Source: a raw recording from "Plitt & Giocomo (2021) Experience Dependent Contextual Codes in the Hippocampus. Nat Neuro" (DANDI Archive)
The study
Head-fixed mice ran virtual-reality linear tracks whose appearance could be blended between two extremes (morph 0 and morph 1) during two-photon imaging of hippocampal CA1. The authors ask how prior experience shapes the way CA1 represents position and context.

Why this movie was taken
It is an unselected excerpt from one of many sessions, collected to relate CA1 activity to track position and morph. Mouse R2 (male, CaMKII-cre hemizygous) is in the rare morph group, trained largely on the extremes. Excitatory neurons express GCaMP6f, brighter as calcium rises. Left: fluorescence. Right: same field, rise above each pixel's clip median divided by local noise; active cells are bright spots, fine speckle is noise. 140 frames, 0 to 44.95 s, about 0.32 s apart (5 raw frames averaged, then smoothed over neighbouring frames), rigidly aligned; slow or constant signal is hidden on the right. Scale not recorded. Laps: 37 (morph 1) until 1.3 s; 38 (morph 1) 2.8-12.5 s; 39 (morph 0) 14.0-29.1 s; 40 (morph 0.25) from 40.0 s. Reward 6.2 s (246 cm). Licking 5.2-9.6, 16.4-24.8, 42.9-44.9 s. Mean speed was lowest at 6-8 s (2 cm/s) and 22-26 s (8 cm/s).

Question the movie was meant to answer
Which CA1 cells are active, when and where in the field, and does activity relate to lap, track position, morph, running or reward?

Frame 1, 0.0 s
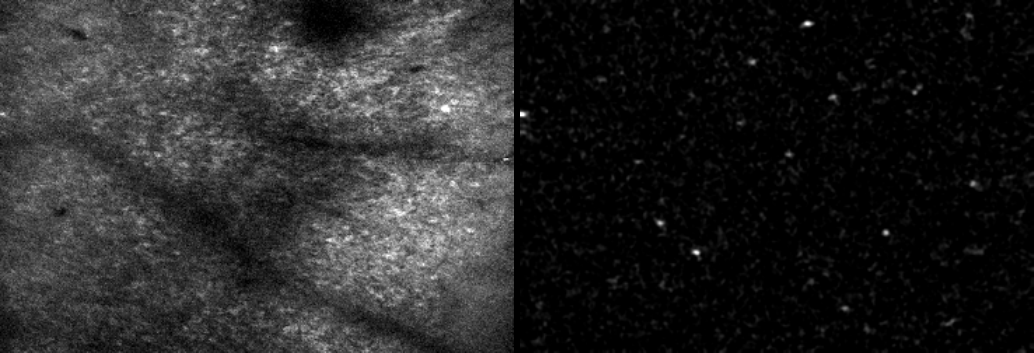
The field is a sheet of CA1 excitatory neurons, mostly pyramidal cells, packed too densely to separate easily at rest. Dark bands crossing the raw image are probably blood vessels that absorb or shadow the light. When a cell fires, especially in a burst, calcium enters and GCaMP6f brightens, decaying over hundreds of milliseconds, so each spot reports recent spiking rather than single spikes. In other work, many CA1 cells are place cells, firing in a limited stretch of track and often changing that firing when the context changes. Laps at morph 1, 0 and 0.25 let us ask whether the active set follows position, context, running or reward.

At the end of lap 37 (morph 1), CA1 is sparsely active: roughly ten cells stand above the noise, scattered across the field, while most of the sheet stays near baseline. The strongest include one near the large dark patch and two fairly close together beside the oblique vessel; compact, weaker ones lie elsewhere. This scatter fits the known lack of strong anatomical ordering of CA1 place fields, but one frame cannot show that these are place cells. One cell is bright in raw fluorescence yet silent in the activity map, suggesting high indicator expression or steadily raised calcium.

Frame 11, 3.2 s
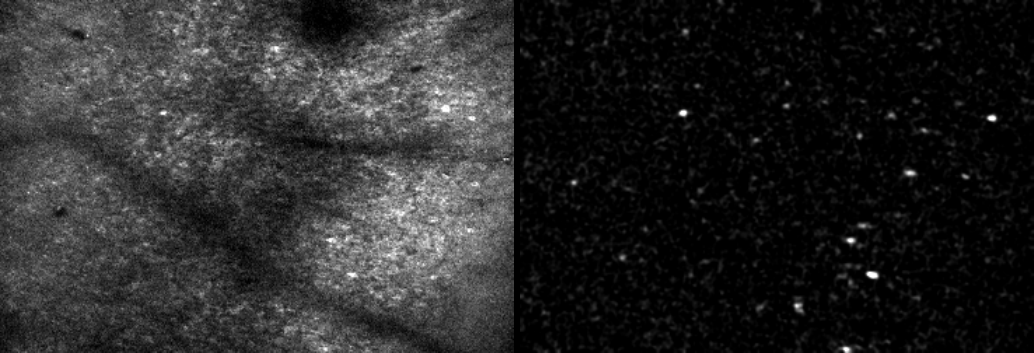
CA1 replaces one small set of active cells with another as the mouse passes from the end of lap 37 into the start of lap 38. Activity swells near the lap end, at about 1 s, then thins to a handful of cells by 1.9 s in the gap between laps. Two neighbouring cells beside the oblique vessel overlap rather than hand over cleanly: one is already active at 0 s and peaks at 1 s, just as its neighbour rises abruptly and outlasts it, and both are near baseline by 2.3 s. A new group then rises before the lap starts at 2.8 s. It includes a cell toward each side of the field and a few near the lower edge, peaks at 2.6-2.9 s, and is fading by 3.2 s, when several others are strong, some bright enough to see in raw fluorescence.

This turnover probably reflects cells tuned to successive positions. The pre-lap group cannot have been triggered by the new track, so it more likely marks the transition or the run through the gap. Licking and reward have not yet occurred, so neither explains it. Both laps are morph 1, so context change is also unlikely. Repetition on later laps would test position tuning.

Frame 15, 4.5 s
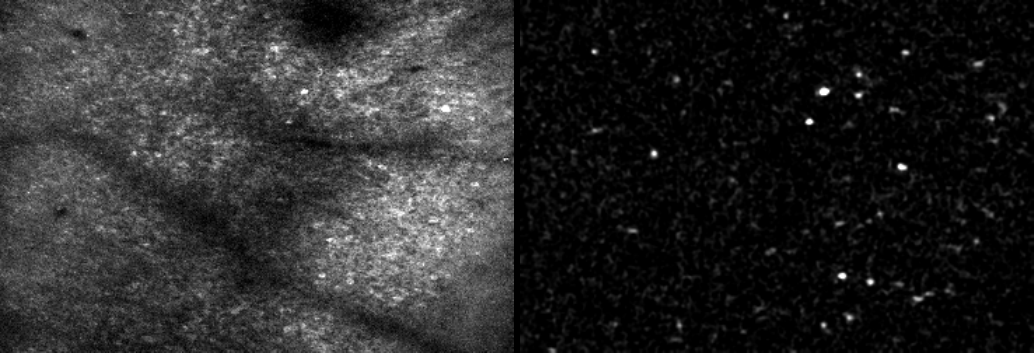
CA1 almost completely replaces its active set within about 1.3 s of lap 38, and it does so through staggered handovers rather than one synchronous switch. The strong cell to the left of centre stays active through 3.9 s, then fades by 4.5 s. A cell below the large dark patch rises abruptly by 3.9 s and stays high, bright enough to see in raw fluorescence, while another close to it joins by 4.2 s. A mid-left cell beyond them is on by 4.5 s.

Cells in the same region also differ in timing. In the dense lower region, one cell falls between 3.6 and 3.9 s as another a few cell-widths away takes over, and by 4.5 s a further cell is on almost touching the site that had faded about half a second earlier. Their peaks sit at distinct, fixed sites, so these are probably separate neurons rather than residual motion.

Morph is constant, and licking and reward are still to come. Sequential place fields are the likeliest explanation, though elapsed time or changing speed could also contribute.

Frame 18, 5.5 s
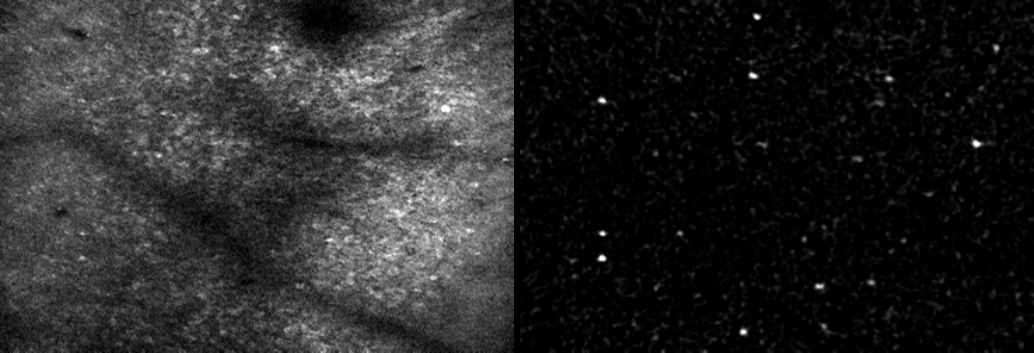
CA1 again replaces most of its active set within about a second, now as the mouse nears reward in lap 38. The strong cell below the large dark patch and its close companion dim by 4.9 s and are near baseline by 5.2 s, a fall fast enough to suggest that spiking stopped and GCaMP6f signal simply decayed. Two cells near them overlap this decline, peaking around 4.9 s before fading in turn, and the mid-left cell follows the same brief course.

A different group takes over. One cell near the lower edge is active by 4.9 s. By 5.2 s, a cell near one side and two neighbours beyond the oblique vessel have risen. The side cell and one of that pair strengthen by 5.5 s while the other only holds, and others farther up the field join.

Licking begins at 5.2 s, before reward at 6.2 s, so reward delivery cannot explain these cells. Position near the reward zone, anticipation, licking or slowing all could; the lower-edge cell slightly precedes licking, but temporal smoothing blurs that order.

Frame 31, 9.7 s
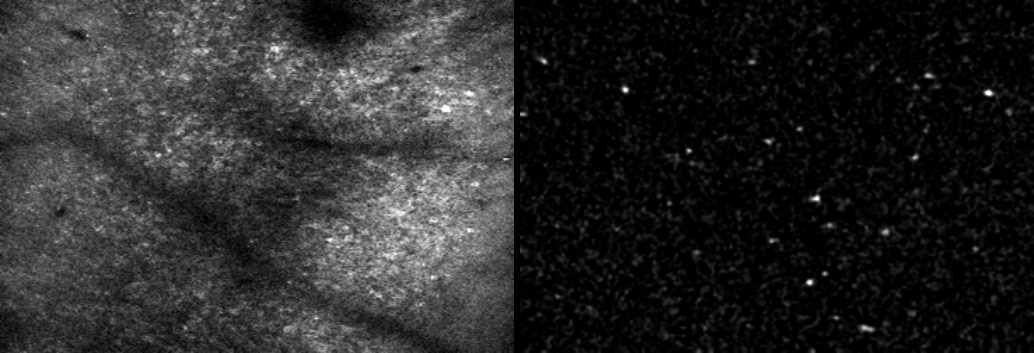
CA1 goes quiet as the mouse slows at reward, then re-engages with a largely new set of cells by 9.7 s. Most of the pre-reward group is gone or dim by 6.1 s, just before reward, so reward cannot have started the collapse. Licking continues to 9.6 s while activity stays sparse, so licking alone does not sustain that group either. The likeliest cause is slowing, with mean speed only 2 cm/s at 6-8 s: in other work, place-cell firing is strong during running and weakens at rest.

A few cells act during the pause. One in the dense lower region is faint at 6.8 s, strong from 7.1 to 7.8 s and nearly gone by 8.4 s. Near the steadily bright cell, a signal is on by 7.8 s, dips, then recovers and shows in raw fluorescence at 9.7 s. Its centre shifts by about half a cell between the two bouts, so two touching cells probably take turns. These may be tied to reward, immobility or position.

The broad return lags the slowest period (6-8 s), fitting resumed running past the reward site. Faster running may also raise the background speckle.

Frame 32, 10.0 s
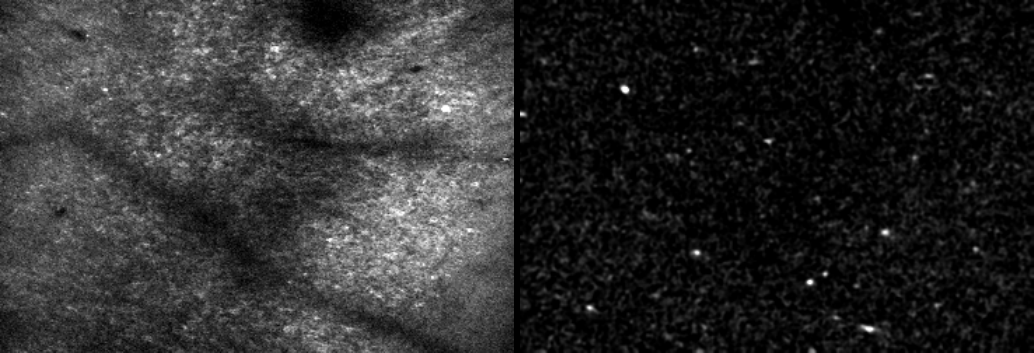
CA1 turns over part of its active set as the mouse leaves the reward area, while a stable core keeps firing. The cell beside the steadily bright one, visible in raw fluorescence at 9.7 s, is near baseline by 10.0 s, and a cell near the middle of the field fades almost as far. Spiking has probably stopped in both. Several other active cells hold their signal, so movement of the whole field out of focus is an unlikely cause.

Two cells below the oblique vessel rise, one of them already faint at 9.7 s, and a cell in the dense lower region strengthens. A close pair near it, the lower-edge cell and a strong upper-left cell all stay on. One of the rising pair, the dense-region cell and a weaker cell at the field's edge also fired at 0-0.3 s, late in lap 37, so part of this set recurs. It does so about 100 cm earlier on the track (near 270-290 rather than 370-390 cm), so exact position cannot be what they share; distance past reward or renewed running could be.

Licking ended at 9.6 s, so it is unlikely to sustain this set.

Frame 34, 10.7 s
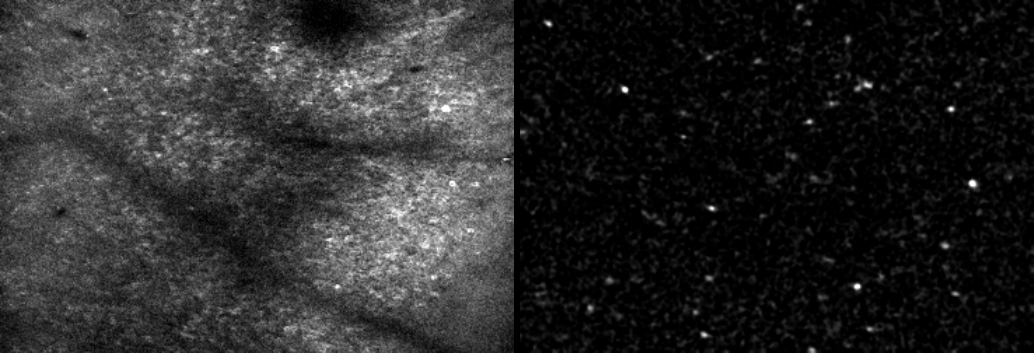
CA1 moves on to another active set as the mouse runs through the late part of lap 38, with outgoing and incoming cells overlapping. In the dense lower region, the close pair falls sharply by 10.3 s just as a nearby cell rises, and that cell is stronger by 10.7 s. The other active cell there fades more gradually. The lower-edge cell holds through 10.3 s, then drops by more than half, while the upper-left cell stays active but dims slightly in raw fluorescence.

A cell toward one side switches on by 10.3 s and strengthens, showing in raw fluorescence as a ring with a dark centre. GCaMP6f usually fills the cytoplasm and is kept out of the nucleus, so this is probably a cell body loading with calcium during a burst. The same site fired at 0-1 s, late in lap 37.

A second wave follows by 10.7 s, mostly in the upper field and including a cell beside the steadily bright one. Licking has stopped and morph is unchanged, so successive positions remain the likeliest driver, with speed or time since reward still possible.

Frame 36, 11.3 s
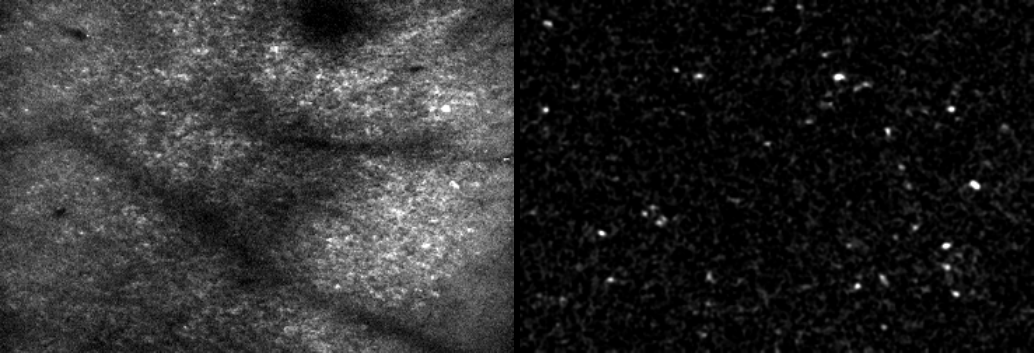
CA1 shifts to its next active set as the mouse nears the end of lap 38, and cells from the end of lap 37 begin to fire again. At 11.3 s the mouse is near 370 cm, where the movie began. The two neighbours beside the oblique vessel that peaked at about 1 s are rising at the same sites, as are a cell below the large dark patch, which grows from 11.0 s as the pair beside it weakens, and one in the dense lower region. Recurrence at a similar stretch of track on a second morph 1 lap is what place fields predict.

The handovers again overlap. The upper-left cell drops to baseline by 11.0 s, so its spiking has probably stopped, while the strong cell in the dense lower region starts to fade only by 11.3 s. Nearby, one cell strengthens and a close neighbour switches on, both by 11.0 s.

The cell seen as a ring, also a lap 37 cell, stays active, but its signal becomes elongated by 11.0 s, probably because a touching neighbour has begun firing. The cell beside the steadily bright one strengthens, becoming distinct in raw fluorescence.

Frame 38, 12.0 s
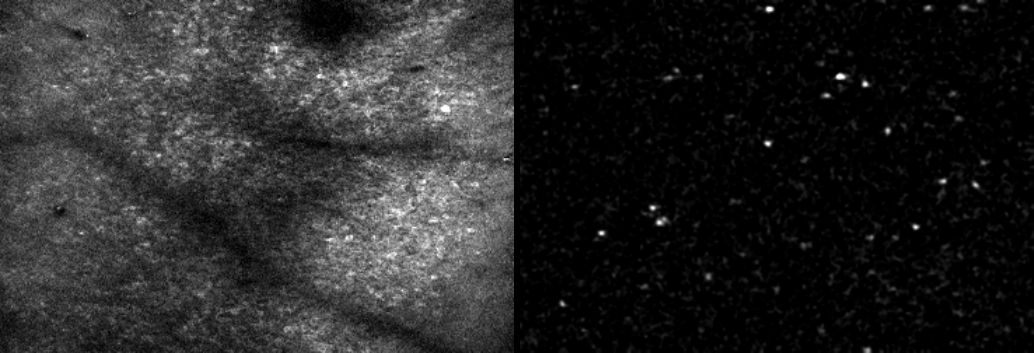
CA1 replays the end of lap 37 in the last second of lap 38: about nine of the sixteen cells that fired at 0.6-1.6 s fire again at the same sites by 12.0 s or soon after, in roughly the same order. They include the pair beside the oblique vessel, the strong cell below the large dark patch, one at the upper edge and one in the dense lower region. Both passages cover roughly the last 60 cm of a morph 1 track at similar running speed, and no comparable overlap appears at distant positions, so these are probably place cells with fields near the track end.

The losses come mainly from the dense lower region. About five cells there dim from 11.6 s and are near baseline by 12.0 s, a fall compatible with GCaMP6f decay after spiking stops, while the recurring cell there strengthens, which argues against a local focus shift. The cell beside the steadily bright one is almost gone by 11.6 s, and the ring-shaped cell fades more slowly as a nearby cell switches on.

Similar speed on both laps means a speed contribution cannot be excluded.

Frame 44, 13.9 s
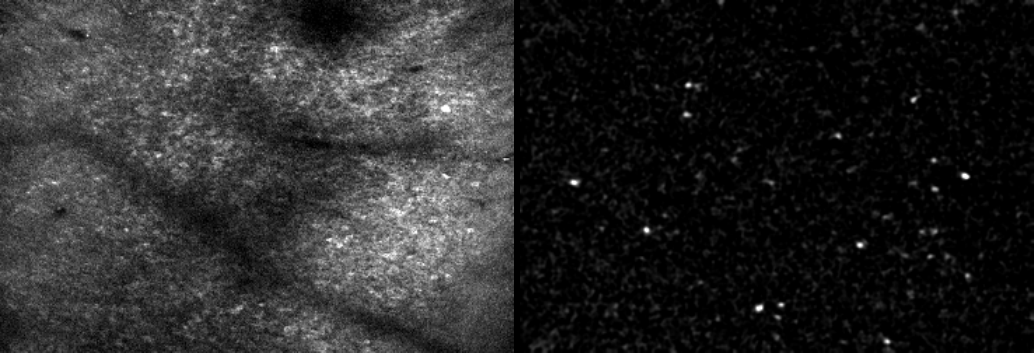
CA1 empties its end-of-lap set as lap 38 finishes, then rebuilds the set it used in the previous gap, before the morph 0 track begins at 14.0 s. The cluster below the oblique vessel fades by 12.3-12.6 s. Near the large dark patch, the strong cell dims while a neighbour, also active after it at the end of lap 37, takes over at 12.3 s and is almost gone by 12.9 s, when the sheet is quietest.

Recruitment then resumes. A cell in the upper left, faint at 12.9 s, is strong at 13.3-13.6 s, then weakens as another just above it rises. Cells at both sides, one below the oblique vessel and a close pair near the lower edge join by 13.6 s, and one in the dense lower region by 13.9 s.

Both side cells, one of the lower-edge pair and the later upper-left cell fired at 2.3-3.2 s, at the same delay after lap 37. Population similarity between these moments (about 0.74) is the highest across any two laps or gaps so far. Most onsets precede lap 39, and the earlier gap led into morph 1, so the upcoming track does not set this group. Distance or time since the morph 1 track ended is likelier.

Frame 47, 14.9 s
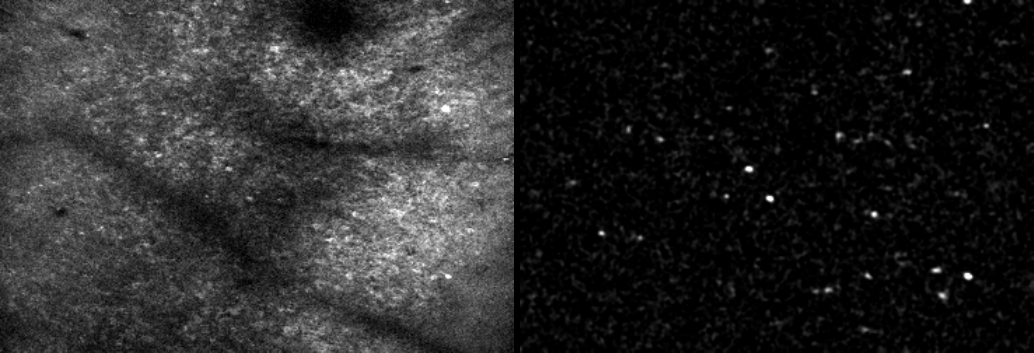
CA1 drops most of its between-lap set as the morph 0 track begins (14.0 s) and recruits a new one within a second. The lower upper-left cell and the one below the oblique vessel fade sharply by 14.2 s; the cell just above the first peaks then and is nearly gone by 14.9 s. A cell near one side follows by 14.6 s. The cell already active in the dense lower region holds through 14.2 s, then falls.

The strongest recruit, at the margin of the dense lower region, rises abruptly by 14.2 s and stays on, visible in raw fluorescence. Another in that region peaks at 14.6 s. Two mid-field cells follow in sequence, one strong by 14.6 s and the other only at 14.9 s, so recruitment is staggered rather than a single response to the track appearing. A fuzzy, star-shaped signal near the strong cell may include dendrites.

Almost none of these cells fired over the same first stretch of lap 38, which was morph 1. A new context map is therefore the likeliest reading, since licking has not started and speed is similar. One entry to each track cannot prove it, and smoothing blurs onset timing around 14.0 s.

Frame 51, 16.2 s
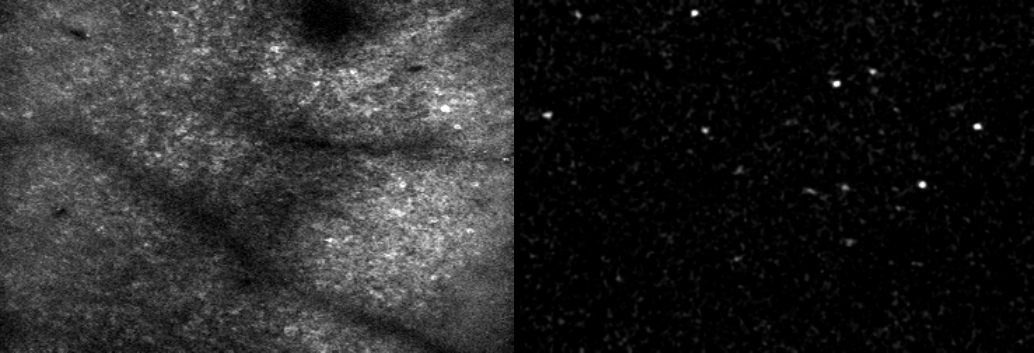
CA1 clears the set it recruited at track entry and, after a brief lull, builds another, so most of the first responders fire for only about a second of the morph 0 lap. The strong cell at the margin of the dense lower region weakens from 15.2 s and is near baseline by 15.5 s, as is the earlier of the two mid-field cells. The later one strengthens, then yields to an elongated signal touching it, which outlasts it at 15.8 s and may be a process or an obliquely cut neighbour.

A cell in the dense lower region is active at 15.5-15.8 s, then fades. By 16.2 s new cells are strong at the upper edge, below the large dark patch and in the dense lower region. One beside the steadily bright cell, already rising at 15.8 s, now shows in raw fluorescence.

Morph is constant here, so these changes probably follow position. Licking begins at 16.4 s, so anticipation or a speed change could contribute to the latest recruits.

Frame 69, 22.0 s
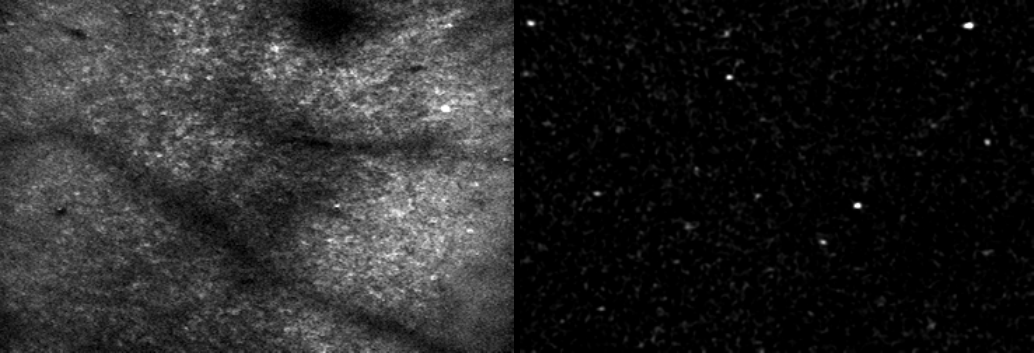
CA1 keeps replacing its active cells through nearly six seconds of continuous licking, so licking does not hold one fixed ensemble on. The cells that were strong at 16.2 s, including the one beside the steadily bright cell, are at or falling toward baseline by 17.1 s, when a cell below the oblique vessel near the lower edge dominates and shows in raw fluorescence. By 19.1 s, three cells below the large dark patch are active, with stronger ones in a far upper corner and near the lower edge. By 20.0 s, three cells to the patch's other side have taken over, with one strong cell in the dense lower region.

Activity is already sparse by 16.8-17.5 s and stays so. At 21.0 s one upper mid-field cell stands out. That cell is still on at 22.0 s, joined by an upper-field cell and by one at the margin of the dense region, visible in raw fluorescence.

Lap 38 also thinned while the mouse licked, but here no reward is recorded. Mean speed halves at 16-18 s and keeps falling, so slowing is a likelier cause than reward consumption, and successive positions probably drive the turnover.

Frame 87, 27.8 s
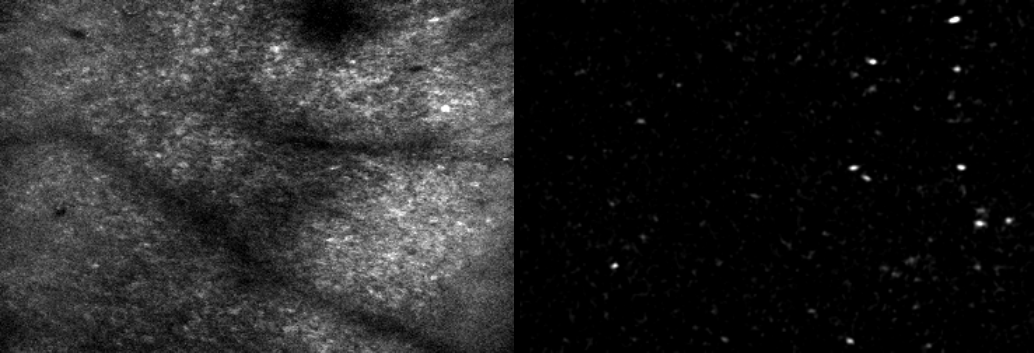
CA1 stays thinly active through the mouse's slowest stretch of lap 39, then re-engages broadly by 27.8 s. The cell at the margin of the dense lower region holds through 23.0 s and is at baseline by 23.9 s. A few others take over: an upper-left cell is on at 23.9 and 24.9 s, while a strong cell in the dense region, on at 24.9 s, is gone by 25.9 s.

One cell beside the large dark patch is faint at 24.9 s but strong from 25.9 to 27.8 s, nearly alone at 26.8 s. Slow passage through its place field could explain such persistence.

About ten cells are active by 27.8 s, including several at the far side of the dense region. As in lap 38, the return lags the slow period, here without a recorded reward, so renewed running or late-track position is likelier than reward. Licking stopped at 24.8 s, too early to be its immediate trigger. Several signals are stretched sideways, so running-related motion may add to some.

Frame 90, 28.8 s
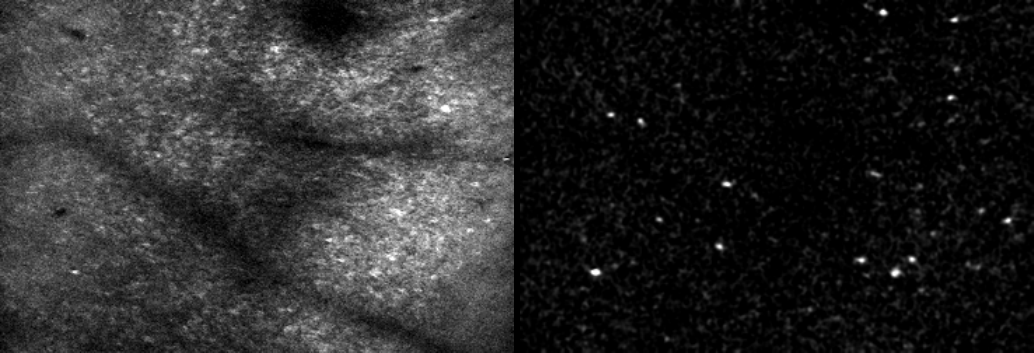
CA1 swaps most of its active set in the last second of lap 39, with some cells handing over to close neighbours. In the dense lower region, one far-side cell falls sharply by 28.1 s as the cell beside it rises, peaks and then dims by 28.8 s. Lower in that region, one cell comes on by 28.1 s, a neighbour is strong by 28.5 s and a third by 28.8 s. Below the oblique vessel, one cell fades as another builds until it stands out in raw fluorescence. Mid-field recruits arrive last.

Licking stopped about 3 s before these onsets and morph is constant, so late-track position is the likeliest driver, with speed an alternative. None of the cells that recurred at the ends of laps 37 and 38 (morph 1) fires here, although the mouse covers the same last stretch of track. That is what context-dependent remapping predicts. The mouse is also much slower here (about 24 rather than 70-80 cm/s), so speed could add to the difference. Background speckle also rises across the field, so the faintest spots are uncertain.

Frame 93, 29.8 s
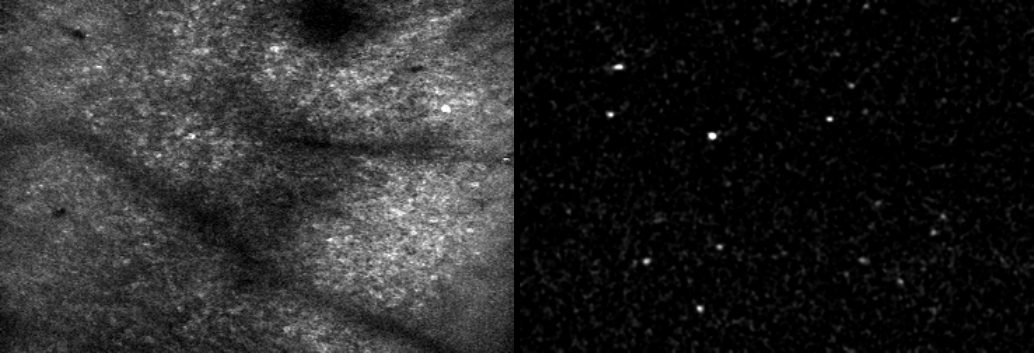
CA1 sheds its late-track set as lap 39 ends (29.1 s) and recruits a smaller one in the gap. In the dense lower region, two of three strong cells fall by 29.1 s, while the third peaks at 29.1-29.4 s and is faint by 29.8 s. The cell below the oblique vessel, bright in raw fluorescence at 28.8 s, dims by 29.1 s and is gone by 29.4 s. These losses follow one another at a pace that fits GCaMP6f decay after spiking stops.

The newcomers lie mostly outside that region. An upper-left cell rises above one that was already active before the lap ended, a mid-field cell turns on by 29.4 s and then shows in raw fluorescence, and one near the lower edge builds by 29.8 s. Losing track cues could drive the later onsets, though speed could contribute.

This is not the group that fired in the two earlier gaps. The upper-left pair here occupies different sites from the one after lap 38, and none of the other shared cells returns. Those cells therefore do not signal every lap transition. They may belong to the period after a morph 1 lap, or to faster running through the gap.

